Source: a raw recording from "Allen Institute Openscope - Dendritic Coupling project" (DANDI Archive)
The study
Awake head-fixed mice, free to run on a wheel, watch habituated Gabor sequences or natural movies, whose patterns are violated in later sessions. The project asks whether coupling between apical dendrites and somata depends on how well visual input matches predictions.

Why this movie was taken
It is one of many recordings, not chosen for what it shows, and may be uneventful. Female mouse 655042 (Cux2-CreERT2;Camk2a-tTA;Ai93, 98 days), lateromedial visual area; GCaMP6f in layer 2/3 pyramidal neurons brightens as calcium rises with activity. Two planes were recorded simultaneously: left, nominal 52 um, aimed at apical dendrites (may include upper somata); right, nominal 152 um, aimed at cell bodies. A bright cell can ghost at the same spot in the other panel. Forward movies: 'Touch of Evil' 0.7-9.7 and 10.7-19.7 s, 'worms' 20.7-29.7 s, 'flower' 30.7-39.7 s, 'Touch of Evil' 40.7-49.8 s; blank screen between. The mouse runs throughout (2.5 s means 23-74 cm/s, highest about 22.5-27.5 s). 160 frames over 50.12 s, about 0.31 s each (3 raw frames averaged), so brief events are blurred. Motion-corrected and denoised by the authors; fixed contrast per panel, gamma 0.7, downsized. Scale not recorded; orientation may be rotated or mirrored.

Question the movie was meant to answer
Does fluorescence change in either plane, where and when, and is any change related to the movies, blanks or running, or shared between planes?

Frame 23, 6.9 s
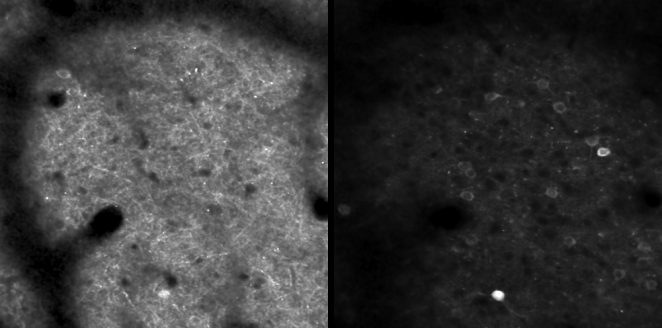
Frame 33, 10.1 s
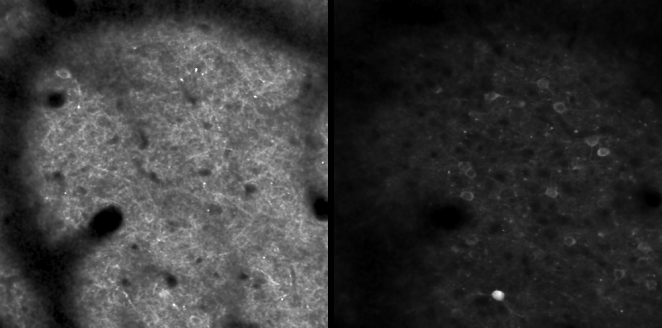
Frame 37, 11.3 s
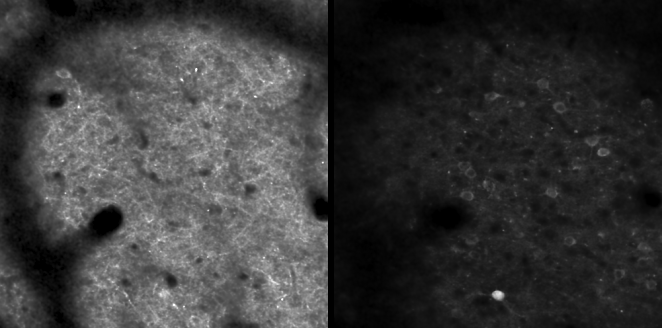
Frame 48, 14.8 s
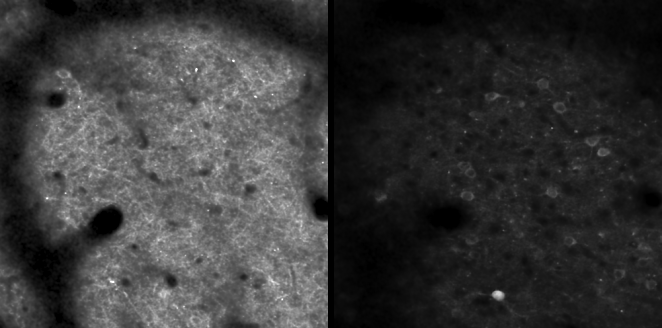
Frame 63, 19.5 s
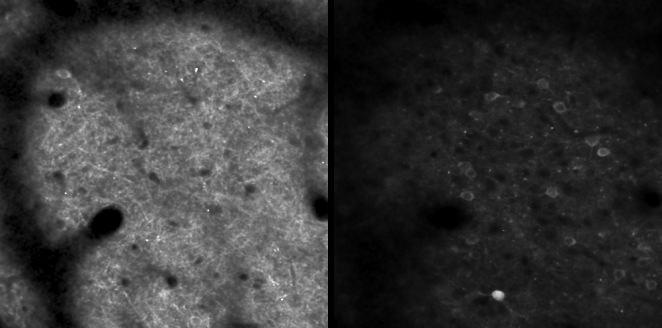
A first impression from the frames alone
A seconds-long calcium hotspot seems to sit on the knobbly dendrite about 15 s before that dendrite first joins the bright neuron's bursts. Frames: a compact spot is bright at 14.2, 14.8 and 15.4 s (peak about 15.1 s) and nearly gone by 17.0 s, while the bright deep neuron shows no burst. By eye on the close-ups, its position coincides with the middle of the knobbly dendrite outlined at 34.0, 41.0 and 45.7 s, and weaker spots recur near there at about 21-30 s. The earlier notes treated it only as a spot near the ghost. The dendrite was dark during the strong 2.5 s burst and active in every burst from 30.6 s. Knowledge: local NMDA-type or store-driven calcium events can be confined to a short dendritic stretch and can change local excitability. Inference: local activity may have come before, or marked, a change in how readily this branch is engaged. One sequence cannot show cause, and a passing bouton or another neurite at the same spot would look alike.

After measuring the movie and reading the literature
Tiny calcium flash on a dendrite, no priming shown
A few-micron spot on a thin nerve-cell branch lit up by itself for about two seconds, and roughly 15 seconds later that whole branch began lighting up with its presumed parent cell, but similar spots elsewhere were followed by branch activity no more often than they were preceded by it.

The proposed link did not pass the test available here. Across six movies, 14 compact spots lie on a segment that also fires as a whole; firing was more frequent after the spot in 8 and before it in 6, or 6 v 6 without the two spots on this branch. That is a coarse test, but it recovers this case.

The observation itself is sound. A thin, beaded process runs beside the bright deep neuron's ghost. One bead lights alone from 14.2 s, peaks near 15.1 s and fades by about 17 s, far above noise (z about 26) and not from motion or a deep-plane ghost. In 4 of 4 later bursts the process's ridge passes about 1 px from it. Most of the signal is gone about 6 px along the branch, with a faint late rise at the next bead, and its long axis is tilted from the branch. A spine, a short stretch of shaft or a touching bouton would all fit; the movie cannot choose.

The branch missed 1 of 1 earlier burst and joined 4 of 4 later ones. Two of its ROIs were within noise at 2.5 s; other parts and the hook showed small signals. The deep basal dendrites were as bright or brighter at 2.5 than at 41 s, though dimmer than in the other three bursts. Participation thus seems to vary, not simply with burst size. The branch follows fixed basal ROIs (r 0.83-0.93), making a common parent likely but not traced.

Several facts weigh against priming. The hook switches with the branch without a spot. Isolated flashes also fell on the outline at 0-1 s and 8.5 s, and 34 comparable dots appear in the field. A random copy of the branch mask catches one 9.5% of the time. A horizontal process brightened at 2.5 and 30.6 s but not with the bursts at 41 and 45.4 s; one part brightened alone at 43.5 s, and its parent is unknown.

Both parts have precedent. Spine activity without the soma is common in L2/3 cells in vivo (PMC6821494), L2/3 branches can fail to show spike-evoked calcium without local input (PMC8979587), and invasion varies between trials (PMC13050696). Francioni and colleagues warn that neighbouring labelled neurites can pass for local dendritic events (PMC6974354). I found no paper, in limited searches, describing a hotspot followed by recruitment of its branch, and this movie does not establish one.

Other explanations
1. Local NMDA or store event that raised branch excitability (first reader): about 4%. For: on the branch, slow, precedes recruitment, 1 missed before and 4 joined after. Against: 6 v 6 elsewhere; the hook switched without a spot; with 1 v 4 bursts the split has a 1 in 5 chance by order alone.

2. Bouton or spine of an unrelated neurite as the spot's source: about 35-40%. For: dozens of similar dots; 9.5% of random placements of the branch mask catch a compact event before frame 97; tilted axis; dense labelling. Against: centroid within about 1 px, match to a bead, no line of co-active boutons nearby (a few distant dots did coincide in time).

3. The 2.5 s burst was weaker: about 10%. For: basal dendrites at 2.5 s were below those at 30.9, 34 and 45.4 s. Against: as bright or brighter than at 41 s, when the branch joined. Soma clipping prevents a direct check.

4. Crosstalk or motion: below 3%. Shifts 0.05 px; deep plane at the spot stays near z 3-5 throughout the event.

5. Branch belongs to another neuron: about 10%. For: missed the 2.5 s burst. Against: r 0.83-0.93 with fixed basal ROIs, though crosstalk could raise this.

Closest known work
NEAREST: PMC6821494 (Kerlin 2019, opened in passages). In vivo L2/3 soma, dendrites and spines; spine activity independent of the soma about 30%, dendrite activity independent of it rare (about 4% above false positives); clustering over about 10 um; branch-specific persistent activity. Same: isolated spot-sized event without the soma. Differs: motor cortex; the passages read do not test later branch participation.

PMC8979587 (Landau 2022, opened in passages): in L2/3 cells back-propagating spikes fail to evoke calcium in particular branches unless local input is added. Same: branch-specific failure. Differs: patch-clamp and uncaging experiments; no switch after a hotspot.

PMC13050696 (2026 review, opened in passages): trial-to-trial failure of spike invasion in distal branches. Same: variable participation. Differs: no hotspot.

PMC6974354 (Francioni 2019, opened in passages): V1 L5 tuft branches highly coupled, branch-specific events under 3%, isolated spine signals; warns that other labelled neurites can mimic local dendritic signals. Differs: L5, sparse labelling.

PMC3880279 (seen in search only): local activity-based decrease in dendritic excitability, opposite in sign to this idea.

LEFT AS NEW: only the order of one spot and one branch's recruitment, which a check does not support as a rule.

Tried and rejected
Priming across spots: 8 after v 6 before, 6 v 6 without this branch. Motion and repeated frames; crosstalk. Recurrences at 21-30 s: drift. String of co-active boutons: none nearby. Weaker burst at 2.5 s: basal dendrites argue against it relative to 41 s only. Random-placement null 9.5%, not corrected for the reader's choice. Same cell in this mouse's other movies: not recognisable.

Could processing make it? Averaging three raw frames (0.31 s) cannot make a 2 s event, and bursts on the same beads last 0.3-0.6 s, so temporal smoothing by the authors' denoising is unlikely. Shrinking from 496 to 328 px limits placement to about 1 px, a single plane cannot separate neurites in depth, and a 50 s excerpt leaves one earlier burst. NOT RUN: full-session and full-resolution traces and a z-stack; not supplied.

